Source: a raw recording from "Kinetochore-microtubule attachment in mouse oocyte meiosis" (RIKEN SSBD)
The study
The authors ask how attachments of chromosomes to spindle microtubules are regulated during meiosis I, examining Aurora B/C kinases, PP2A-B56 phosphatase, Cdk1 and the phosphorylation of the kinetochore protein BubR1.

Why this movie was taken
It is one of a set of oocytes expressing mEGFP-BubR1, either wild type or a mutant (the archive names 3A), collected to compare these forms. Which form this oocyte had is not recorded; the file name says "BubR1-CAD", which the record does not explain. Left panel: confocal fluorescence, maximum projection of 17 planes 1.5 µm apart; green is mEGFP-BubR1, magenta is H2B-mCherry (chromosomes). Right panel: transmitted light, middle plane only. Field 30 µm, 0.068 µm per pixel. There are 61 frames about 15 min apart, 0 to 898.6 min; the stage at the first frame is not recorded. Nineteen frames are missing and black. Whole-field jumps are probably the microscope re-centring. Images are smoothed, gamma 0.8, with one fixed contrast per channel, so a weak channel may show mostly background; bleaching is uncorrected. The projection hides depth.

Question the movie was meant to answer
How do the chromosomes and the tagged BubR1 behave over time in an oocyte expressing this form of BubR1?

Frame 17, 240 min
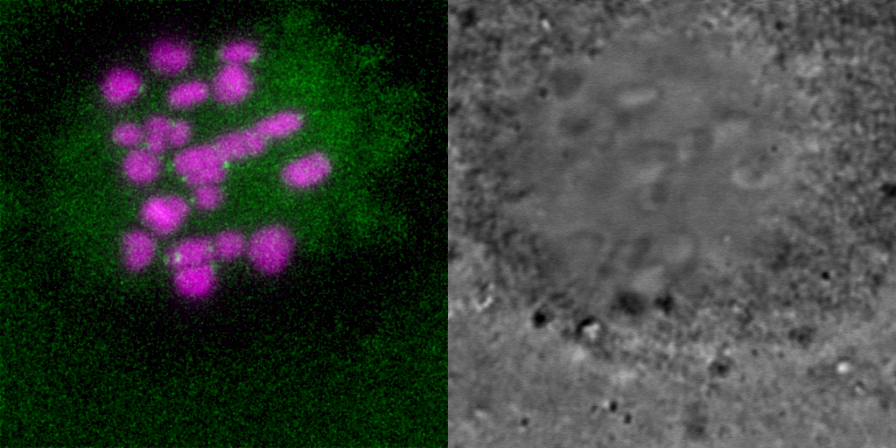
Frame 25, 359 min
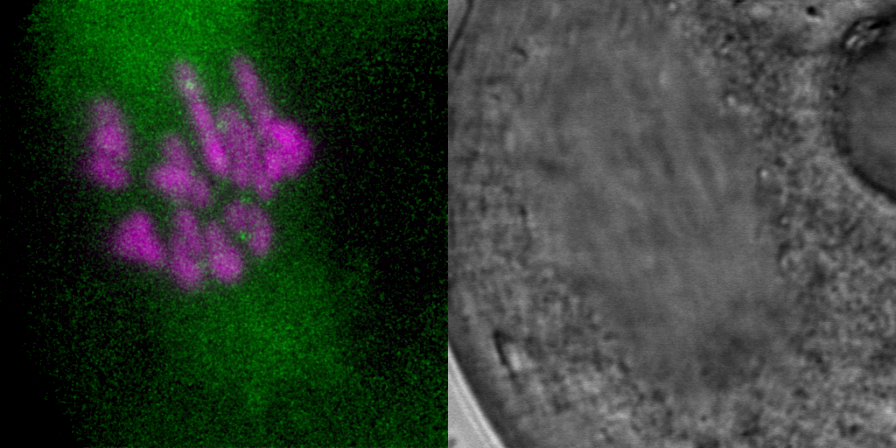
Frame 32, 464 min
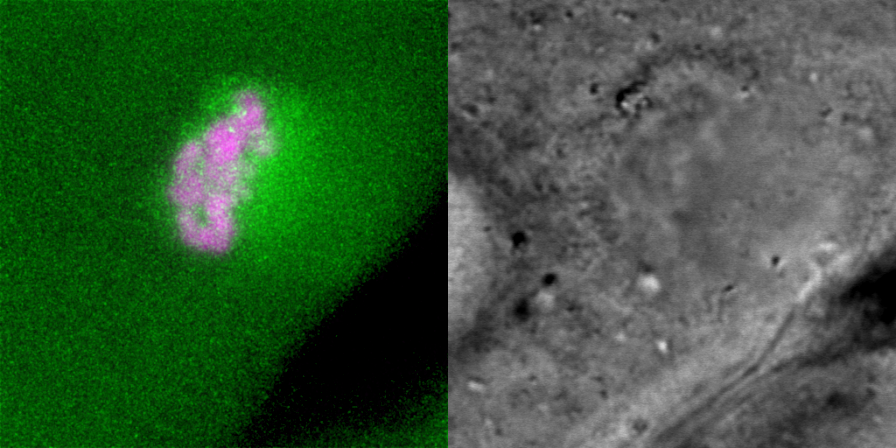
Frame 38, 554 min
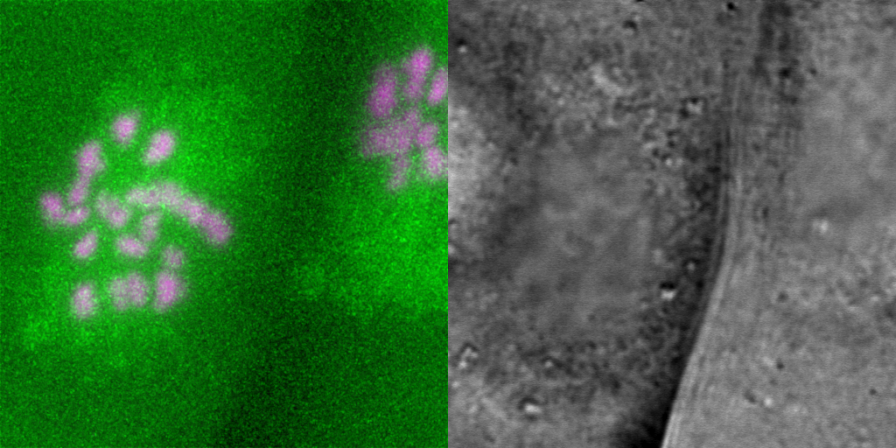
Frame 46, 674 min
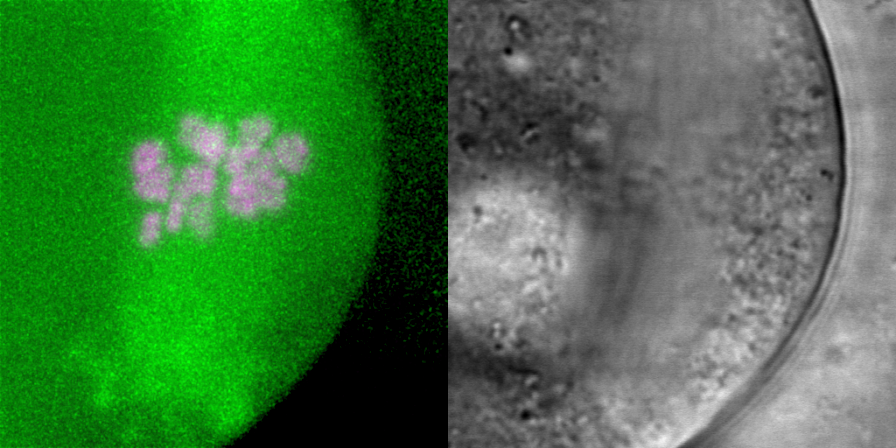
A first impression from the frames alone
Meiosis I appears to divide nearly equally, giving two products that both enter meiosis II. Seen: a cleft at 404 min, then by 554-584 min two BubR1-expressing cells pressed together along a front crossing almost the whole 30 µm field, each with condensed chromosomes in its own BubR1-rich clear zone. At 359 min the spindle lies side-on to the nearest edge and no pole is seen reaching the cortex. Known: mouse oocytes normally extrude a small polar body after the spindle migrates, and failed migration can give 2-cell-like oocytes. Inference: the neighbour is the sister product and migration failed. Whether the tagged BubR1, the injection or the large rounded body contributed is unknown.

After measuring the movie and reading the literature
Egg splits in two; equality not shown
In 1 of 4 filmed mouse egg cells the piece left beside the tracked one after the first division looks larger than usual, but the camera view is too small to show that the split was equal.

Two things must be said first. The test that the claim needs, whole-cell size of both products, cannot be run: neither cell is whole in any frame of the 30 µm field. And the claimed side-on spindle, with no pole near the cortex, is contradicted in part: at 359 min the axis is oblique and a pole zone starts 3-4 µm from the edge.

What is seen, in 1 of 1 oocyte, is a division with two lasting products. A cleft lies beside telophase chromosomes at 404 min. Thin parallel lines then separate the cells in one transmitted-light plane. A second condensed chromosome set enters at 479 min. The black gap narrows from a median of 6-7 µm at 449-479 min to 1 µm at 524 min and none at 554 min. I infer a sister product in the same zona, at about 85%, because two zonae would not close up. Against this, the gap was once wide enough for a zona, and anaphase falls in two black frames.

Is the neighbour too large for a polar body? At fr 40 a strip about 30 x 11-15 µm is visible with no far edge. In 4 of 4 readable frames the two cells fill the field, against 0 of 11 in L21 and 0 of 8 in L3. That favours an enlarged body, about 60%, but it depends on where the field is centred. Several measures do not help: L21 also has a boundary over 20 µm and condensed chromosomes beside it, the neighbour's green level (0.74-0.83) overlaps L21's 0.27-0.84, and the outer radius matches L3. A normal product could be about 18 µm deep, from the published control ratio of 3.08 and an oocyte diameter of about 72 µm (established knowledge). Near-equality is therefore only about 20% likely.

The projection could contribute. It merges 24 µm of depth, so a tilted boundary is blurred, rotation could close the gap, and overlapping planes can widen the neighbour's outline. It cannot create the second chromosome set, and the thin lines are from one plane. Cropping and missing frames are the main limit.

No cause is tested. The round body occurs in 3 of 3 siblings, and the BubR1 form is unrecorded. The source paper was not found. Two-cell-like meiosis I divisions are well known (PMC3256179; PMC4074394). What is left as new is at most one unmeasured case. A whole-oocyte image would settle it.

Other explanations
1. Ordinary first polar body, flattened or tilted, about 30%. For: L21 has long contact and condensed chromosomes; published controls have ratio 3.08, so a product about 18 µm deep would be normal; pole near cortex. Against: the 30 x 11-15 µm strip has no end in 4 of 4 frames.
2. Moderately enlarged polar body from an oblique or incompletely migrated spindle, about 35-40%. For: axis parallel to the edge at 344 min, oblique at 359 min. Against: size unmeasured.
3. Near-equal two-cell-like division, about 20%. For: long flat boundary, filled field. Against: no size, no repeat in 3 siblings, pole near cortex.
4. Separate injected oocyte with its own zona, about 10-15%. For: 6-7 µm black gap at 449-479 min; no whole-cell view. Against: gap closes, appears at the cleft at telophase, matched chromosome state.
The large round body as cause: unlikely, about 5%; similar bodies occur in 3 of 3 siblings.

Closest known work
PMC3256179 (passages opened), the nearest: mouse oocytes with raised cAMP or inhibited myosin II divide into two similar daughters because the chromosomes stay central; untreated and IgG-injected controls gave none, and 55 control oocytes had a furrow ratio of 3.08±0.13 (minimum 1.68). Same: possible large second product. Differs: whole cells measured, known treatment.
PMC4074394 (passages opened): DMSO gives large polar bodies and two-cell-like MII oocytes; after sperm injection each half extrudes a second polar body. Same: both products competent for meiosis II. Differs: drug, fixed cells.
PMC8962687, PMC11095938, PMC9993042 (not opened; search openings): large polar bodies after LRRK2 or FMNL2 loss; Plk1 needed for cortical polarity.
PMC7363986 (passages opened): cites the source paper; the passages read say nothing on division size.
Left as new: at most one unmeasured case in an oocyte with tagged BubR1 and no known treatment.

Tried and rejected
Circle fits for cell size: L3 gives the same local radius, and adjacent frames 24 and 25 give 31 and 67 µm. Boundary curvature: L21 gives both bulging (fr 44) and flat (fr 47). Equal green level as proof of sisterhood or size: after boxes were moved away from the spindles the ratio is 0.74-0.83 and overlaps L21. DIC texture as a cell marker: not discriminating. Spindle angle in L21: coherence 0-0.26, not used. Furrow ratio and far edge: not computable, since neither cell is whole and fr 42-45 are black.

